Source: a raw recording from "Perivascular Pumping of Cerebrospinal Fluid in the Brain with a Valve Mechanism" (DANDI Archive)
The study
The authors image penetrating branches of the middle cerebral artery in living mice by two-photon microscopy, at two depths (0 and 100 µm), and puff air on the whiskers to study functional hyperemia, the blood-flow response to neural activity. They ask how arterial wall motion could pump cerebrospinal fluid along the spaces around these vessels.

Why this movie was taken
It is recording 10 from mouse 314, a female C57BL/6JRj aged 87 days, in the deeper plane (100 µm by session name; the stock description says 0 µm). FITC dye in the blood makes vessel lumens bright, so their width reports diameter; the fluid around the vessels is not labelled. Single grayscale panel: the round profile near the centre is the penetrating artery in cross-section; the other vessels are not identified. Baseline 0 to 30 s, air puffs 30 to 60 s (protocol timing), no stimulus 60 to 89 s. Each of the 178 frames averages 57 raw frames (0.5 s), so heartbeat pulsation is not resolved. Contrast is fixed; motion and bleaching are uncorrected. Scale not recorded; the picture may be rotated or mirrored. Comb-like edges are a scan artefact.

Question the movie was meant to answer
Does the artery's diameter at this depth change in relation to whisker stimulation, and if so, when and how?

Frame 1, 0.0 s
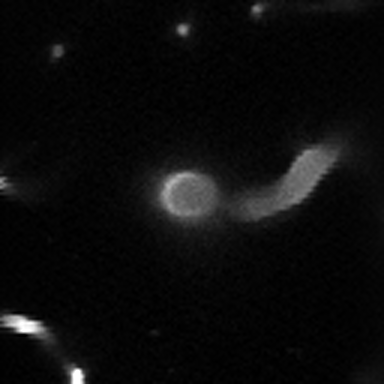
The penetrating artery carries blood from the pial surface down into the cortex, and smooth muscle around its wall sets how much reaches the capillaries below. FITC fills the plasma, so the lumen appears as a nearly round, sharply bounded disc. The muscle, the perivascular space and the surrounding neurons and astrocytes are unlabelled and stay dark. The disc is brighter along one side of its rim, perhaps because red cells, which exclude dye, crowd the core and leave a plasma-rich layer at the wall; a tilted vessel could also contribute. A curved vessel runs up to the artery and fades beside it, so it may be a branch leaving the focal plane or simply a neighbour. The small bright spots and short segments farther away are probably capillaries cut across or obliquely.

In other work, whisker-evoked activity makes neurons, astrocytes and endothelium signal the smooth muscle to relax, widening arteries within a second or two. The wall's outward movement could displace fluid in the perivascular space, which is the study's interest. Here the artery is at rest, 30 s before the puffs, with an open, perfused lumen. Its tone is presumably partial, but one frame cannot show that, or any spontaneous vasomotion.

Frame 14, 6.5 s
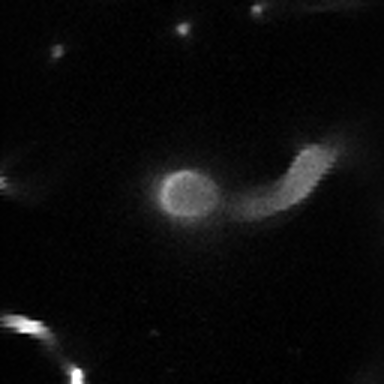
The artery stays open and perfused, and its wall may have relaxed very slightly before any whisker stimulus. The lumen is about 1.5% wider at 6.5 s than over the first few seconds, with most of the gain in the last two seconds. If real, this would fit spontaneous vasomotion: in other work, arteriolar smooth muscle drifts between more and less tone over roughly ten seconds as its calcium rises and falls, even without imposed stimulation. A brief spontaneous whisking bout could do the same, but behaviour is not recorded here.

The change is close to the limit of what can be read by eye. The neighbouring curved vessel fades a little where it approaches the artery, and the bright capillary near the edge reaches further along its slope, while the distant capillaries hold position. A small shift in imaging depth could therefore account for part of it. This is best treated as baseline variability against which any puff response must stand out.

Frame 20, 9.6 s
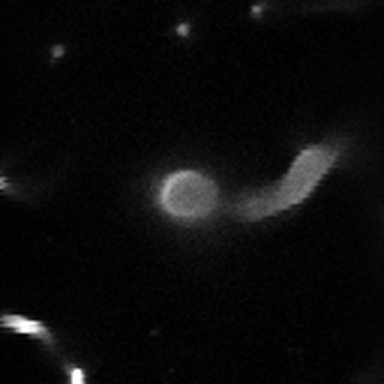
The artery holds a nearly steady tone through this stretch of baseline. Its lumen gains at most about half a percent between 6.5 and 9.6 s, which is within the scatter, so the slight widening suggested earlier neither grows clearly nor reverses. A full vasomotion swing would probably have begun to turn back by now, so that idea gains no support, though a slower drift remains possible. A nearly steady diameter suggests that the smooth muscle's contractile force is balancing blood pressure, with little net wall movement to displace perivascular fluid at this time scale.

The tissue, however, makes a small quick movement near 8.6 s. The curved neighbour regains about a tenth of its signal at the end facing the artery, while the sloping link of the bright capillary dims and the artery's profile shifts slightly sideways. Opposite changes in two sloping vessels fit a small change in depth better than a change in calibre or flow. The capillaries stay perfused.

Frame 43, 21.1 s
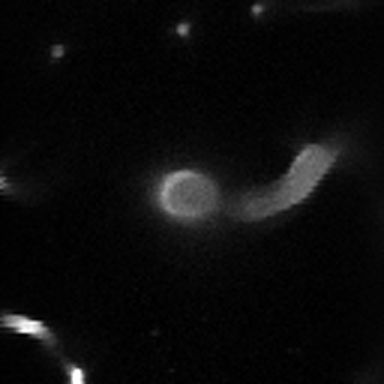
The artery keeps its resting tone through another 11 seconds of baseline. Its lumen stays nearly round and wanders by no more than about 1%, with no distinct widening followed by narrowing. In other work, spontaneous vasomotion cycles in roughly ten seconds, so this interval could have held about one full swing. The suggestion of vasomotion at 6.5 s is therefore weakened, although a swing of a percent or less could be hidden in the scatter. The smooth muscle is probably holding a stable contraction against blood pressure, leaving little slow wall movement to displace perivascular fluid.

The curved neighbour ends the interval slightly fainter beside the artery, mainly after about 18 s, and the bright capillary near the edge shows a little more of its sloping stretch. A small change in imaging depth, opposite to the one near 8.6 s, explains both better than separate changes in these vessels' calibre. The lumen of the artery is almost unaffected, as expected for a vessel running nearly straight down through the plane.

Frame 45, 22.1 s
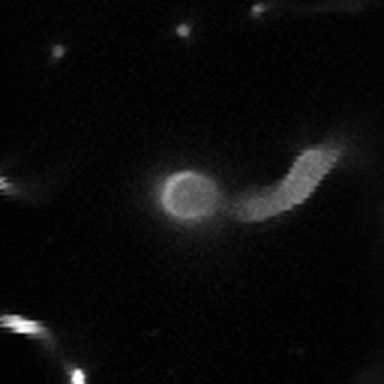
The brain tissue probably jumped slightly relative to the imaging plane, while the artery kept its tone. Most of the change falls between 21.6 and 22.1 s. The artery shifts by a small fraction of its diameter, but its lumen stays the same width to within flicker, so there is no sign that smooth muscle contracted or relaxed.

A purely sideways shift does not fit, because the bright capillary's in-focus stretch slides the opposite way to the artery. The curved neighbour gains signal both at its faint end beside the artery and at its far end, the bright capillary's sloping link dims by about a quarter, and another capillary near the field edge brightens. Together these suggest a shift in depth, with sloping vessels cut at new points, in the same direction as the smaller one near 8.6 s.

The cause is unseen. In other work, brief body movements displace the brain this fast, and locomotion or whisking can dilate arteries a second or two later. Any widening just after this could therefore be spontaneous, since the puffs have not begun.

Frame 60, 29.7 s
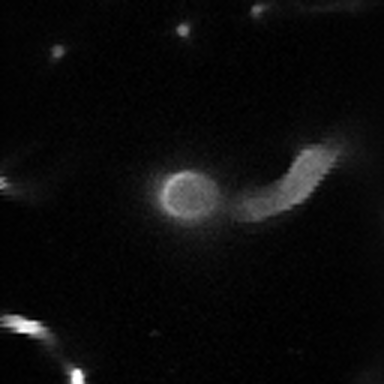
The artery ends the baseline with its resting tone unchanged. Its lumen is as wide and as round at 29.7 s as at 22.1 s, to within about half a percent, so the smooth muscle shows no net relaxation or contraction. In other work, dilation linked to movement or whisking appears within a few seconds. No such widening follows the jump at 22.1 s, so that jump was probably a passive displacement of the tissue, or came with too little neural activity to relax the wall visibly.

The tissue creeps back rather than staying displaced. Toward the end of the interval the curved neighbour fades at the end facing the artery, the bright capillary's in-focus stretch slides back along its slope and its link brightens, and the artery's profile begins to return. These changes undo most of the shift at 22.1 s, with no clear change in either vessel's calibre. A quick jump followed by a slow return looks like tissue slipping and resettling, though the cause is unseen.

With puffs due at 30 s, the artery has a fairly stable reference diameter: it has wandered by about 1% either way, so an evoked dilation should exceed that to be convincing.

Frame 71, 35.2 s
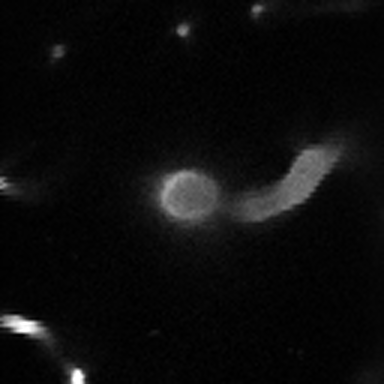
The artery probably begins to dilate in the first five seconds of the scheduled puffs. Its lumen starts to widen about two seconds after puff onset, gains roughly 1.5% by 34.2 s and 2 to 2.5% by 35.2 s, which exceeds its wander through the baseline. The timing fits smooth muscle relaxing to whisker-evoked signals: in awake mice, penetrating arterioles reach a first peak within five seconds of sustained whisker stimulation (PMC9780254). The response is weak, however, since average dilations of about 8% are reported for penetrating arterioles (PMC8270975). This artery may lie outside the most strongly activated whisker territory, the puffs may have recruited little activity, or tone may be hard to release; none of these can be seen here.

The tissue also jumps in depth at 34.7 s, in the same direction as at 22.1 s. The curved neighbour regains some of its faint end beside the artery, while the bright capillary's in-focus stretch slides back along its length and its link dims. The jump could exaggerate the last step of the widening, but the artery was already wider before it, and the similar jump at 22.1 s left the lumen unchanged.

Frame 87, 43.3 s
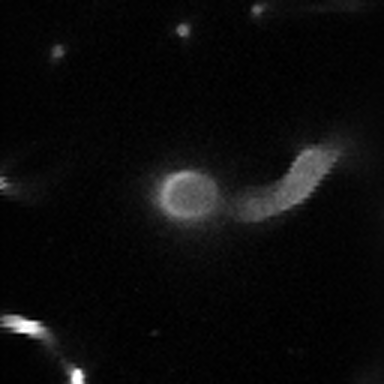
The artery eases from its early peak but stays slightly dilated 13 s into the scheduled puffs. Its lumen falls back from about 2.4% above baseline near 35 s to about 1% by 39 s, then holds 1 to 1.5% wide to 43.3 s. An early peak that relaxes to a lower plateau suggests that the smooth muscle regained part of its tone while input continued. In awake mice, sustained whisker stimulation adds a later dilation that exceeds the early one (PMC9780254); no such growth has appeared yet. A wall movement this small would displace little perivascular fluid.

The tissue drifts back slowly in depth from about 41 s. The curved neighbour dims a little beside the artery, and the bright capillary's in-focus stretch slides along its length and reveals more of its sloping link. The artery stays wider than baseline both before and during this drift, so depth alone does not explain its size. Neither sloping vessel shows a calibre change that stands clear of these depth changes.

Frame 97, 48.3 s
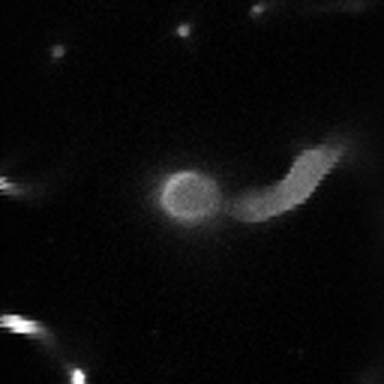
The artery remains slightly dilated at 48.3 s, 18 s into the scheduled puffs, at about 1.5 to 2% above baseline. The small rise after 43.3 s could be the start of a slow late relaxation of the smooth muscle: in awake mice, the late phase of a sustained whisker response builds over such times and depends partly on astrocyte calcium (PMC9780254). Neither cell type is labelled here, and the rise is less than 1%, so this is a guess. The widening involves both axes of the lumen.

The tissue jumps in depth again in the last half second. The curved neighbour abruptly regains signal at the end facing the artery, while the bright capillary's in-focus stretch slides back along its length and its sloping link dims. The artery had already reached its width before this jump and does not widen with it, so a different cut through the vessel is a poor explanation. Slight dilation that itself displaces the tissue is also unlikely, because the jump is much faster than any change in the wall.

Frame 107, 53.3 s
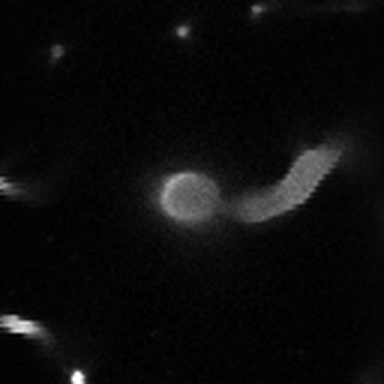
The artery stays only slightly dilated late in the scheduled puffs, about 1.2% above baseline from 49 to 53.3 s. The small gain before 48.3 s does not grow, so there is still no strong late relaxation of the smooth muscle, although continuing whisker input may be holding the lumen a little open. The tissue stays near its new depth, so the retained width is unlikely to come from a moving cut level.

The clearest change is in a capillary. The bright capillary dims along its in-focus stretch by about a tenth from 51.3 s, and the bright spot at the other end of its sloping link dims at the same time. Both belong to one vessel, the distant capillaries keep their brightness, and the tissue is not jumping, so neither bleaching nor depth explains this well. More red cells passing through this capillary, displacing labelled plasma, is the likelier reading, and could reflect a redistribution of flow among capillaries. Another small capillary flickers more strongly than before, which also suggests uneven passage of red cells, but flow itself is not resolved.

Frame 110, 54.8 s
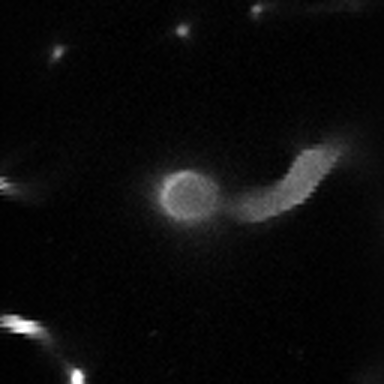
The artery stays slightly dilated 25 s into the scheduled puffs, at up to about 2% above baseline, so the smooth muscle may have relaxed a little further. The gain since 53.3 s is below 1% and coincides with tissue drift, so it needs caution.

The bright capillary and the spot at the other end of its link regain signal together from about 53.8 s. Dimming and recovery within about three seconds argue against bleaching and fit a passing excess of red cells in that vessel. At almost the same time one small distant capillary brightens by roughly 30 to 40% and gains a faint tail, while the next capillary beside it does not change. A switch in one profile alone suggests that its red cells have thinned out or stopped passing.

The tissue meanwhile begins to drift back in depth, slowly rather than in a jump. The artery shifts by a small fraction of its diameter, and the curved neighbour dims slightly at the end facing it without an obvious change of calibre. The plasma signal at the artery's rim keeps the same contrast with its core.

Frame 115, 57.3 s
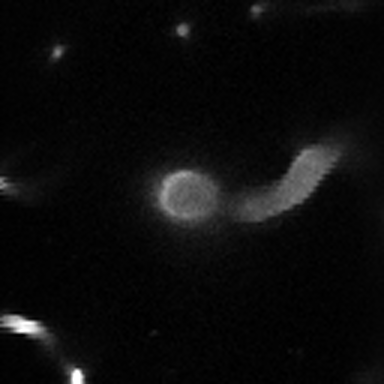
The artery stays dilated by about 2% to 57.3 s, almost at the end of the scheduled puffs. Its smooth muscle has probably held this slight relaxation through the late part of the whisker input, although the amount is small enough that one trial cannot prove the cause.

A small distant capillary has probably lost its red-cell traffic. Since about 54 s it has stayed roughly a quarter brighter than before, and its usual flicker has almost vanished, while the capillary beside it flickers as usual. A steady, bright plasma signal means few or no red cells are crossing the plane: either flow has paused with plasma in the lumen, or only plasma is entering. Transient stalls of single capillaries, often lasting seconds, are known in mouse cortex (PMC10495839). What would block it here is unseen.

The tissue continues its slow drift back in depth. The curved neighbour dims further at the end facing the artery, and the bright capillary reaches slightly further along its slope. The artery's plasma-rich rim remains brighter than its core; each frame averages many passing red cells, so this is probably a sustained distribution, with vessel tilt or focus contributing to its unevenness.

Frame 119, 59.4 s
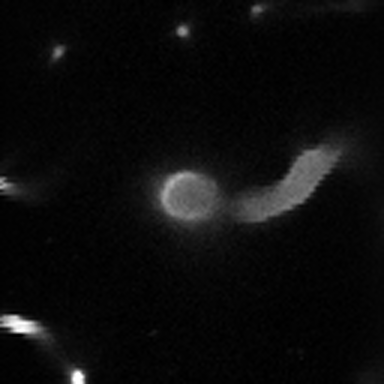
The artery reaches the end of the scheduled puffs still about 2% wider than baseline. The smooth muscle has probably held a slight relaxation through nearly 30 s of scheduled input, with an early peak near 35 s and a second gentle rise after about 54 s. Whether the puffs drove this patch of cortex is not shown, and a change this small would need repeated trials to be certain.

The tissue jumps in depth between 58.9 and 59.4 s, as it did at 22.1, 34.7 and 48.3 s. The curved neighbour regains signal at the end facing the artery, while the bright capillary's in-focus stretch retreats along its slope and its link dims. The jumps now recur at intervals of roughly 11 to 14 s and started before the puffs, so the stimulus does not set them.

The small distant capillary keeps its steady, bright plasma signal straight through the jump, which supports a lasting loss of red-cell traffic over a focus effect. The artery's rim keeps its usual contrast with the core.

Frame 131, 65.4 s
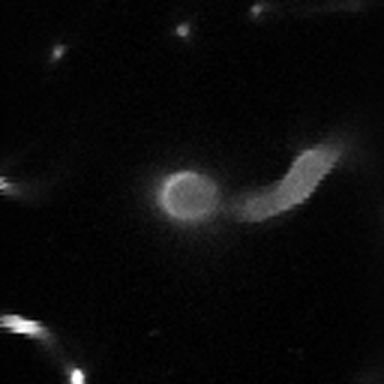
The artery narrows back to its resting width in the first five seconds after the scheduled puffs. Its lumen falls from about 2% above baseline at 59 s to about 1% by 61 s and close to zero by 64 to 65 s. Recovery that starts as stimulation ends supports a small evoked dilation: in awake mice, penetrating arterioles dilated by whisker puffs return to baseline after the stimulus (PMC9780254). The smooth muscle probably regained its tone as the dilating signals faded. The whole excursion remains only about 2%, so coincidence with spontaneous drift is not excluded.

The tissue drifts slowly back in depth after the jump at 59.4 s. The curved neighbour dims at the end facing the artery, and the bright capillary reaches a little further along its slope and shows more of its link. The small distant capillary keeps its steady, bright plasma signal, now for more than ten seconds, so its red-cell traffic is probably still interrupted.

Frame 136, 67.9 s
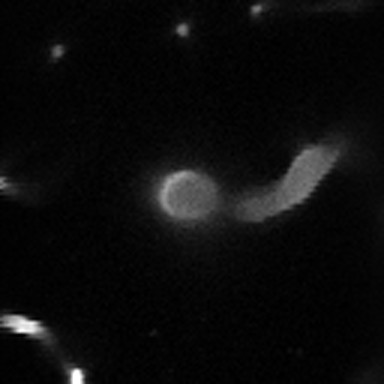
The artery stays close to its resting width at 67.9 s, eight seconds after the scheduled end of the puffs. Its lumen lies within about 1% of baseline, so the smooth muscle has largely recovered its tone and shows no constriction below rest. The slight gain since 65 s is within the wander seen before stimulation.

The small distant capillary keeps its bright, steady plasma signal until about 67.4 s, then begins to dim. Its red-cell traffic had probably been interrupted for some 13 s, and the dimming may mark red cells re-entering the lumen.

The tissue has probably crept very slightly further in the same direction as before 65.4 s. The curved neighbour is marginally fainter near the artery, while the bright capillary reaches a touch further along its slope and its link is a little clearer. Both stay filled with labelled plasma.

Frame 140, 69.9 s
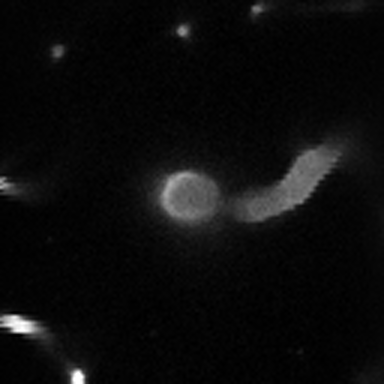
The artery keeps its tone at 69.9 s, ten seconds after the scheduled end of the puffs, while the tissue around it shifts back in depth. Its profile moves by a small fraction of its diameter, between 69.4 and 69.9 s, but the lumen stays within about 1% of its resting width. The smooth muscle therefore shows no undershoot so far.

The small distant capillary returns to its earlier brightness by 68.9 s and flickers again. The change comes about a second before the tissue moves, so it probably marks red cells passing once more rather than a new cut level. Flow in this one vessel was probably interrupted for about 14 s.

The tissue then reverses its slow creep in one abrupt jump. The curved neighbour regains signal at the end facing the artery, the bright capillary's in-focus stretch retreats along its slope and its link dims. The jump follows the last one by about 10 s, and it is far too fast for vessel tone. A repeated brief movement, or tissue that creeps and slips, fits; its cause is unseen.

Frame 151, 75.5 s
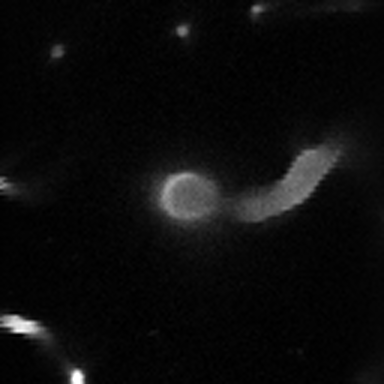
The artery is back at its resting width at 75.5 s, about 15 s after the scheduled end of the puffs. Its lumen is roughly 1% smaller than at 69.9 s and lies within half a percent or so of baseline. This completes the return from the small dilation seen during the puffs; it is not yet a post-stimulus undershoot, because it does not clearly pass below the resting range.

A different cut through the vessel contributes little. The tissue creeps back in depth, with the bright capillary reaching further along its slope and the curved neighbour fading slightly at the end facing the artery. Yet the earlier jumps in depth did not change the lumen in any consistent direction, so its size follows stimulus timing better than depth. All the main vessels remain filled with labelled plasma, with no visible loss of perfusion.

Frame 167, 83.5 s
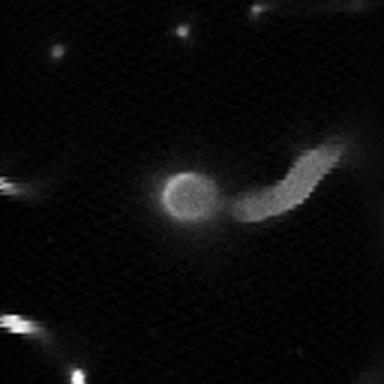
The artery narrows slightly late in the recording, more than 20 s after the scheduled end of the puffs. Its lumen holds its resting width to about 79 s, then loses 1 to 2% by 83.5 s. Smooth muscle regaining extra tone could do this: models of these arterioles predict a post-stimulus undershoot when the myogenic response outlasts the stimulus (PMC13138759). The delay is long, however, and the lumen was almost as narrow in the first seconds of the movie, so slow spontaneous drift is at least as likely.

The tissue shifts a little near 80 s, then jumps abruptly between 83.0 and 83.5 s. The curved neighbour regains signal at the end facing the artery, the bright capillary's in-focus stretch retreats along its slope and its link dims, and the artery shifts by a small fraction of its diameter. The jump resembles the one at 69.9 s and comes about 14 s after it. Narrowing began before this jump, so the new cut level may add to it but probably did not start it.

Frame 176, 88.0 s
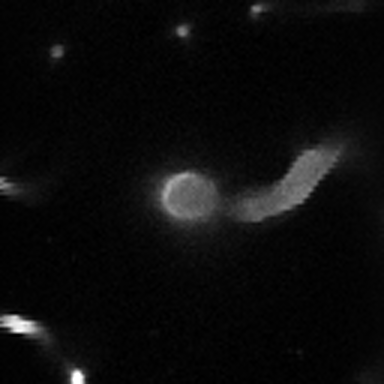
The artery stays slightly narrowed at 88.0 s, 28 s after the scheduled end of the puffs. Its lumen holds at 1.5 to 2% below baseline from 83.5 to 88.0 s, so the smooth muscle keeps whatever tone it gained after 80 s. Across the movie, the lumen widened by 1 to 2.5% during the scheduled puffs, returned to rest within about five seconds of their end, and drifted narrower late on. The widening is probably a weak response to the whiskers; the late narrowing could be an undershoot or unrelated drift.

The tissue creeps back in depth again, as after each earlier jump. The bright capillary reaches further along its slope and its link brightens, while the curved neighbour fades at the end facing the artery. A quick jump followed by slow return, repeated every 10 to 14 s since baseline, suggests a regular movement or tissue that creeps and slips, though no body signal is recorded to identify it.

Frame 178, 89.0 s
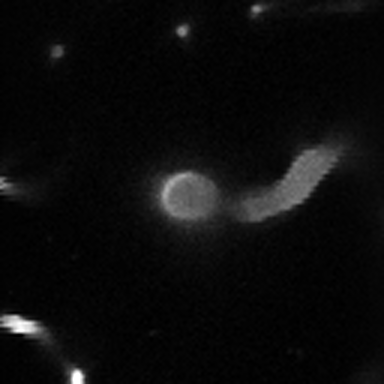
The artery holds its slightly narrowed width through the last second of the recording, 29 s after the scheduled end of the puffs. Its lumen stays about 1.5% below baseline and nearly round from 88.0 to 89.0 s, so the smooth muscle shows no further constriction or relaxation. The end of the record leaves open whether this narrowing would recover.

The tissue creeps very slightly further in depth. The curved neighbour fades a little more at the end facing the artery, and the bright capillary holds its extended stretch while its faint link strengthens a little. All these vessels still carry labelled plasma.

The artery's rim stands out around more of its edge at 88.5 s, then mainly along its persistently brighter side again at 89.0 s. That single-frame change is flicker from passing red cells, focus or noise; the brighter side itself lasts.

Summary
The penetrating artery carries blood down into the cortex, and tone in its wall smooth muscle sets its width. FITC-filled plasma shows the lumen but not the muscle, neurons or perivascular fluid. During baseline (0 to 30 s) the lumen wandered by about 1%, after starting some 1.5% narrow. During the scheduled puffs (30 to 60 s) it widened slightly: it began to open near 32 s, peaked about 2.4% above baseline near 35 s, eased to about 1%, and was again near 2% from 54 to 59 s. It returned to its resting width by 64 to 65 s, then narrowed to 1.5 to 2% below baseline after 80 s.

The surrounding tissue also moved. It jumped in depth near 8.6, 22, 35, 48, 59, 70 and 83.5 s, each time within about half a second, and crept back slowly in between. The curved neighbour brightened where it approaches the artery at each jump, while the sloping link of the bright capillary dimmed. The neighbour may have been 1 to 3% wider from about 30 to 79 s, but depth contributes. One small distant capillary probably lost its red-cell traffic from about 54 to 68 s. The main vessels stayed filled with labelled plasma.

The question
Probably yes, but weakly. The artery widened by 1 to 2.5% during the scheduled puffs, starting about two seconds after onset and recovering within about five seconds of the end. The depth jumps do not explain it: the widening began before the jump at 34.7 s, other jumps left the lumen unchanged or slightly smaller, and at matched tissue position the lumen was still about 1.5% wider during puffs than in baseline. The same measurement in an earlier recording of what appears to be the same artery shows repeated dilations of about 6%, the first at similar timing, so the vessel can respond more strongly. One trial with slow drift of similar size, including the late narrowing, leaves the link likely rather than proven. Puff delivery and neural activity are not shown, so the weakness cannot be assigned to the smooth muscle.

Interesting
1. The artery's plasma signal is brighter along the same side of its rim throughout. Red cells crowding the core could leave a plasma layer, made uneven by upstream curvature or a nearby branch. The asymmetry is clear; its cause is uncertain, since tilt could produce it. Labelled red cells and a depth stack would test this.

2. The tissue jumps every 10 to 14 s and creeps back, starting before the puffs, while the artery keeps its width across most jumps. The rhythm is clear; a recurring breath or body movement, or tissue that creeps and slips, are guesses. It might also shear perivascular fluid, another guess. Breathing and behaviour records, fast volume imaging and a perivascular tracer could test these.

3. A small capillary brightens by about a quarter near 54 s, almost stops flickering, and reverts near 68 s, while the one beside it does not change. Few or no red cells were probably crossing it: a stall of about 14 s, or plasma-only flow. Single-capillary stalls in mouse cortex mostly last less than 8 s (PMC10495839). A line scan along it would decide.

4. The edge capillary is much brighter than the artery. In other work, narrow vessels carry fewer red cells per volume, leaving more plasma dye. Confidence is low, because depth, blood absorption and uneven scanning near the field edge also matter. Recentring that capillary and counting red cells by line scan would test it.

